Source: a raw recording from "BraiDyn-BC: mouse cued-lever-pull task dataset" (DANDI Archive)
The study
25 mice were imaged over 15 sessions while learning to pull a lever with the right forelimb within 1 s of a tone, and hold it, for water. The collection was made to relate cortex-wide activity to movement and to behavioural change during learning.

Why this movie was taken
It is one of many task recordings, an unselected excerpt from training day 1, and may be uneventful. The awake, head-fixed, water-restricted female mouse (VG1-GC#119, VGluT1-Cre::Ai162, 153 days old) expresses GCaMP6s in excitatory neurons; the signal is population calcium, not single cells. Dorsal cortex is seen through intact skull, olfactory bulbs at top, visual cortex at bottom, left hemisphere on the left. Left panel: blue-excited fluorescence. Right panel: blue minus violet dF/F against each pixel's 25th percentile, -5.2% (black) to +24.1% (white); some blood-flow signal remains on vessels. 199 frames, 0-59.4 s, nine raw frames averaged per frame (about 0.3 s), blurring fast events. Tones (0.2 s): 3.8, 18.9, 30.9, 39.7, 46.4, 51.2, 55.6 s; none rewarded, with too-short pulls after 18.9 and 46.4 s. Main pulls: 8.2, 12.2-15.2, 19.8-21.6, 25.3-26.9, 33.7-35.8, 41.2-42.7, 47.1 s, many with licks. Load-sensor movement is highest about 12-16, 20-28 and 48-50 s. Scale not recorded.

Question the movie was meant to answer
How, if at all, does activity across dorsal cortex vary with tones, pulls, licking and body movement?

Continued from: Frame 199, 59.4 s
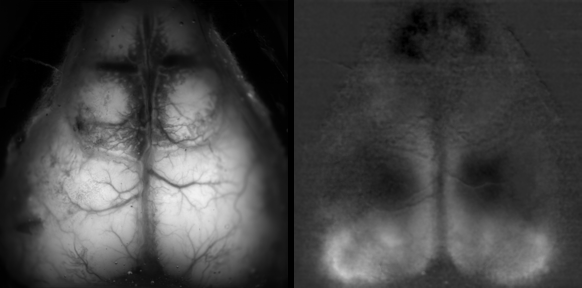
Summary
Excitatory neurons of dorsal cortex work as coupled regional networks, linked across the midline and with thalamus; GCaMP6s reports their pooled recent firing. In this minute, cortex alternated between movement-related recruitment and low states. Around pulls accompanied by licks, both hemispheres were recruited within about 0.3 s (8.4, 12.6, 20.1, 33.9, 41.4, 47.4 s), strongest in parietal, probably limb and trunk, cortex and sometimes in lateral, probably face, cortex. Frontal activity was brief, whereas parietal activity lasted through continuing body movement (20-27 s; still present at 27.6 s), probably sustained by sensory feedback.

Some bouts ended in suppression below baseline, deep in frontal and lateral cortex at 10.8 s and in visual cortex at 45.9 s. In several low states, retrosplenial cortex rose while somatosensory cortex stayed low (11.4, 39.0, 46.5-46.8 s) or near baseline (54.0 s). Visual cortex switched on at 59.1-59.4 s without a listed event. The olfactory bulbs usually followed parietal cortex by about 0.3-0.6 s, perhaps with sniffing, but sometimes rose alone (6.6 s) or first (33.0 s). Sinus flares came with licks or pulls; image shift was too small to cause them, so they are probably a fast vascular change, as reported in draining veins at movement onset (PMC11931294).

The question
The movie answers partly. Activity varies clearly with movement: broad bilateral rises accompany pulls (8.4, 20.1, 41.4, 47.4 s), and parietal activity continues between pulls while load-sensor movement is high (22.5-24.0 s); over the clip, parietal signal follows load-sensor movement closely (correlation about 0.9). Every clear broad recruitment at a pull coincides with recorded licks, whereas brief pulls without licks (13.1, 14.1, 20.9, 26.9, 35.8, 42.4 s) add little frontal activity and no clear sinus flare, so licking and body movement probably contribute more than the lever itself. These pulls were short and mostly inside bouts, so the separation is incomplete; in another day-1 mouse, licks without pulls were also often followed by parietal rises. The lever had been released by 35.1 s, so the effect of holding cannot be judged. No focus unique to left forelimb cortex appears consistently; the clearest left bias (23.4 s) falls between pulls. Tones evoke no reliable broad response (3.8, 18.9, 30.9, 39.7 s); 51.3-51.6 s, and a brief visual rise at 55.8 s, are ambiguous. With few events and no rewarded trials, neither causes nor learning can be judged.

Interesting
1. Retrosplenial cortex rises apart from somatosensory cortex in some low states. Across the quiet periods the two are nearly uncorrelated (about 0.1) rather than opposed, and over the whole clip they rise together (about 0.5), so this is decoupling more than steady antagonism. An internal resting network could explain it; lagged regional correlations with pupil and face video across sessions would test it, with hemodynamic controls.

2. Visual cortex joins different partners: it is suppressed beside raised retrosplenial cortex until 58.5 s, then strongly active with it at 59.4 s while parietal cortex stays low. Rebound or arousal could explain this. I am confident of the switch but not the mechanism; recordings in darkness with pupil tracking and local electrodes would help.

3. The olfactory bulbs swing between strong activity (27.6 s) and below-baseline levels (45.9, 59.4 s), usually trailing cortex but sometimes acting alone. Sniffing is plausible, but Ai162 signal there could include centrifugal inputs as well as mitral and tufted cells. Confidence in sniffing is low to moderate; recording respiration, then blocking the nostrils or silencing feedback, would separate these sources.

